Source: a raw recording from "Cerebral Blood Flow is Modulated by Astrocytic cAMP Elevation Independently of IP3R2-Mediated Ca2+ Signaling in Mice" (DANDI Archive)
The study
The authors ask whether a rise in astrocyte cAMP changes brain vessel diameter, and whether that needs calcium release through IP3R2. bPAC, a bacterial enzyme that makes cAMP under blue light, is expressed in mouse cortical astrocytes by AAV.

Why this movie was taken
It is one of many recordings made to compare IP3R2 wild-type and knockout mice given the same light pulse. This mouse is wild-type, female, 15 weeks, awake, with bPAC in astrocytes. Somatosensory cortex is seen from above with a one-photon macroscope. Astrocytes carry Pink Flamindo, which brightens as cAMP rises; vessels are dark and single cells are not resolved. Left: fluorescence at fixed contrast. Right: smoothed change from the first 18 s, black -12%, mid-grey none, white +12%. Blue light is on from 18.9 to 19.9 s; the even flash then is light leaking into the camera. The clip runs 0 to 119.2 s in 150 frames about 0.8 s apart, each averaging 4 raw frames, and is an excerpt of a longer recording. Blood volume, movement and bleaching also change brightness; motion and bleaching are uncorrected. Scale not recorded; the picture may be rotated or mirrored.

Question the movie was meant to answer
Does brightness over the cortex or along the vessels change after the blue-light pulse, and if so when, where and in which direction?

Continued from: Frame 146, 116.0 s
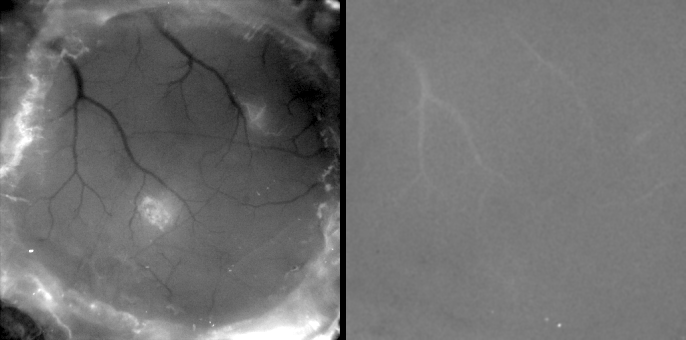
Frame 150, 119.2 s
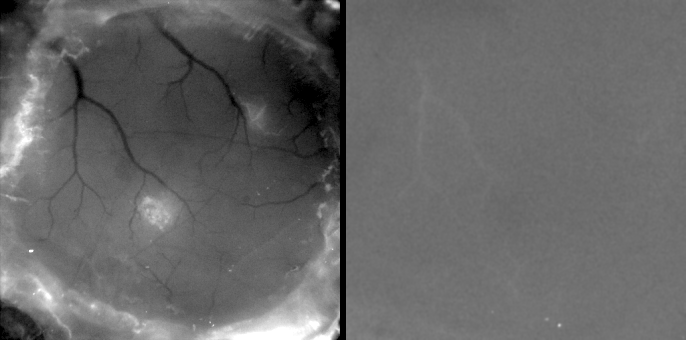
The nearer pial tree ends holding perhaps slightly less blood than at baseline. Its broad paleness weakens by 116.8 s, leaving two thin pale lines along the trunk's edges, seen again at 118.4 s, and weak paleness continues along both daughter branches at 119.2 s. Paleness at both edges would fit slight narrowing, since blood leaves the margins first. Over the last 8 s this tree's shadow averages a few percent narrower and 5 to 10% shallower than before the light, which sharper focus would not do, as it would deepen the shadow. The other tree shows no such consistent change; its trunk goes from pale to faintly dark at 118.4 s, then neutral.

The astrocytes show no renewed cAMP signal almost 100 s after the pulse. Pink Flamindo slips to about 2% below baseline across the window, matched by the rim and with no ring around the large patch, so bleaching, blood volume or illumination could cause it. Overall, this mouse shows a probable early, fading cAMP rise, a brief darkening of both pial trees about 3 s after the light, and a late, slight paleness of the nearer tree. Neither vessel change can be assigned to bPAC from this recording alone.

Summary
Astrocyte endfeet wrap penetrating vessels, so astrocyte cAMP could alter the signals that set smooth muscle and pericyte tone. bPAC tests this by making cAMP under light. Before the pulse, tissue signal wavered by a percent or two, and the pial trees alternated between pale and dark by about 0.5%. During the pulse (18.9 to 19.9 s), leaked light hid any response.

At 20.8 s, Pink Flamindo was 5 to 10% above baseline inside the window, strongest around the large bright patch, with the rim at 3%. It held with small dips to about 34 s, then declined unevenly, sooner in the bright patch than in the ring around it. It was weak by 55.2 s, mostly gone by about 78 s, and level with the rim by 92.8 s. Early cAMP synthesis followed by phosphodiesterase breakdown probably explains this. Both pial trees darkened briefly at 22.4 to 23.2 s, by up to about 1.5% relative to tissue, then kept fluctuating. From about 64 s the nearer tree was pale in nearly every frame, by about 0.5% on average, while the other tree averaged no change. The clip ended with tissue and rim about 2% below baseline, probably from bleaching, blood volume or illumination.

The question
Partly. Cortical brightness rises after the pulse across most of the window, most strongly around the large patch, and fades over about a minute (20.8, 34.4, 55.2, 77.6 s). The direction fits a cAMP rise. Sensor photoactivation is a less likely cause of the long signal: it fades within about a second in R-GECO1, which shares the mApple core [PMC3586699], and blue light alone barely changed Pink Flamindo in cells [PMC5544736]. A control lacking bPAC is still needed.

Along the vessels, two changes follow the pulse. Both trees darken about 3 s after the light, about three times more than before it in the nearer tree, which suggests a brief gain in blood without measurable widening. Later, the nearer tree pales and its shadow becomes slightly shallower and narrower, which suggests mild narrowing. Neither is proven to come from bPAC: blue light alone dilates surface arterioles in naive mice [PMC5290324], and slow spontaneous drift was sampled for only 18 s. Vessels also darkened relative to tissue soon after the pulse in the other wild-type and knockout recordings examined, so nothing here singles out IP3R2.

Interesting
1. The large patch brightens less in percent than its ring (20.8 s), but gains nearly as much absolute signal, so a bright background probably dilutes a normal response. Its signal then falls sooner, and the weak zone spreads beyond its edge (55.2, 64.0 s). Faster cAMP clearance, local bleaching or extra blood could do this. I am confident of the pattern, not its cause. Test: histology for bPAC, sensor and GFAP, and a cAMP-insensitive sensor.

2. The signal falls to the rim's level sooner near the trees' upstream ends than around the patch and downstream (55.2 s). Less bPAC or light, faster cAMP clearance, or more blood could explain it; confidence is moderate for the pattern, low for clearance. Test: map expression and light, then repeat with a phosphodiesterase inhibitor.

3. Both trees darken early, but only the nearer tree stays pale late (92.8, 119.2 s). This could be tree-specific narrowing, or an artery-vein difference; confidence is moderate for the pattern, low for its cause. The tissue shifted by no more than about 0.1 pixel, so sideways movement is not the explanation. Test: two-photon diameter measurements with vessel typing, no-light trials, and blue light in mice without bPAC.

